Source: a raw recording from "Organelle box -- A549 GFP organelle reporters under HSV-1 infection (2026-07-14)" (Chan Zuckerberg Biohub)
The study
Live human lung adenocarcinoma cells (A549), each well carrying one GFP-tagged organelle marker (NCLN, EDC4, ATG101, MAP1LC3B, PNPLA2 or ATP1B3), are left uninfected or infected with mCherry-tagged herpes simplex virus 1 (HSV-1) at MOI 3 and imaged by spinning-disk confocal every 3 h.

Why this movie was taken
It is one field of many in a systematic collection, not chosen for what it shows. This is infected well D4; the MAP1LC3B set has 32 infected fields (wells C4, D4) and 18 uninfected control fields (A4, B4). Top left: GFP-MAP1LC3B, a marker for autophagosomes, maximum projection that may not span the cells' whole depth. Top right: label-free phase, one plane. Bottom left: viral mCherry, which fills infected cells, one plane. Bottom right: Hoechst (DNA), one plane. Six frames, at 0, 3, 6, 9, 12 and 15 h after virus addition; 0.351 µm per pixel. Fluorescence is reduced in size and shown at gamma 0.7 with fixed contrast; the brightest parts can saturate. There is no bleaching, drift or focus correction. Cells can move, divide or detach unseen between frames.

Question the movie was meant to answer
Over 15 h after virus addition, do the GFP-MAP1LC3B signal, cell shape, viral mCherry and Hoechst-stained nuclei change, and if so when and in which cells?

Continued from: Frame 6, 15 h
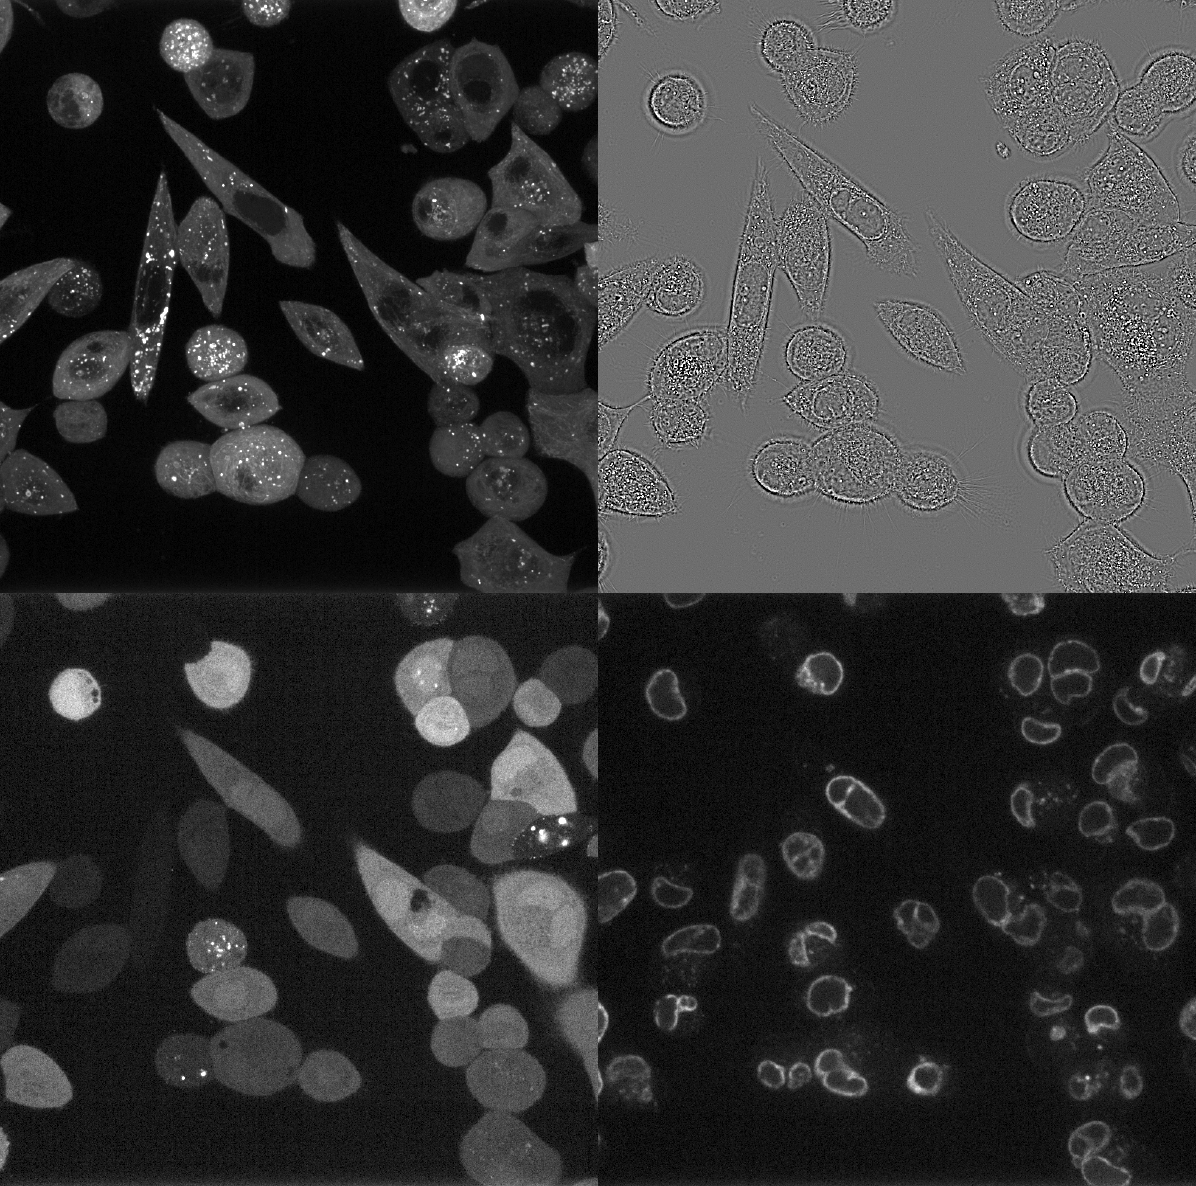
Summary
A549 cells recruit LC3 from the cytoplasm onto autophagosomes, and HSV-1 turns their nuclei into replication sites while modulating autophagy (known from other work). At 0 h the cells were spread, with mostly diffuse LC3 and intact nuclei. By 3 h, LC3 puncta were larger in a few cells and some cells had rounded, all before detectable mCherry. Viral expression appeared at 6 h in a few cells, filled nearly half of the cell area by 9 h, and reached late cells, including the giant one, by 15 h. The sheet contracted mainly between 3 and 9 h, without losing nuclei or lysing widely. Nuclei hollowed with the same timing: about two in ten at 6 h and six in ten by 9 h, with sharper rims at 12 h, as expected if replication compartments fill the interior. Puncta per cell area peaked at 9 h, partly because cells contracted, then fell. Several followed cells lost punctate LC3 as mCherry appeared or strengthened; even the most packed cell thinned after 9 h. Viral suppression of autophagosome formation with continued clearance would explain this, as would shutoff of LC3 synthesis.

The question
Yes, all four readouts change. LC3 puncta grow in some cells by 3 h and in more by 6–9 h, then decline: the giant cell's right-hand neighbour and the short spindle by 9 h, the cell above the giant one from 12 h, the giant cell at 15 h. The tall spindle still gains. Field-wide, the number of puncta falls throughout while those remaining are larger and brighter up to 9 h. Rounding starts at 3 h, also in mCherry-negative cells, and cell cover falls from 79% to 43% by 9 h, then levels off. mCherry appears at 6 h and rises through 15 h. Chromatin hollowing is first clear at 6 h and widespread by 9 h. Two other infected fields repeat these trends. In three uninfected fields the cells keep spreading, puncta per cell area fall by about half, nuclei stay filled or divide, and no mCherry appears. The contraction, hollowing and retained puncta therefore go with infection rather than time in culture. Remaining limits are unmeasured flux, single-plane nuclei, 3 h gaps, and not knowing whether controls received a mock inoculum.

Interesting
1. LC3 may accumulate before strong viral expression and then fall. The giant cell, the cell above it and the round cell beside the tall spindle show this order; confidence is moderate, because rounding alters the projection and diffuse LC3 also dims, by about a third in infected fields against a fifth or less in controls. Tracking many cells with a flux reporter that avoids mCherry, with bafilomycin and an ICP34.5-mutant virus, would separate formation from clearance.

2. Viral mCherry concentrates into bright spots in a few cells: the LC3-packed cell from 9 h, and one at the right edge at 12–15 h that has little diffuse reporter around them. Uninfected cells have none, so autofluorescence is unlikely. The spots do not coincide detectably with LC3 puncta, but the single plane against a projection weakens that test. Reporter surviving in lysosomes, aggregates or virus-containing structures are possible. Lysosome and capsid staining, with matched planes, would test it.

3. Adhesion loss precedes detectable reporter, yet is reversible. The giant cell's right-hand neighbour balled up at 3 h, was elongated and mCherry-positive at 9 h, and rounded again by 15 h. In infected fibroblasts, transcription of integrin adhesion genes falls and many of the proteins drop by 8 h (PMC7925104), which could drive the contraction, but respreading needs another explanation. Confidence is moderate, given the gaps; minute-scale imaging of adhesion and actin markers, with mock-infected controls, would test it.

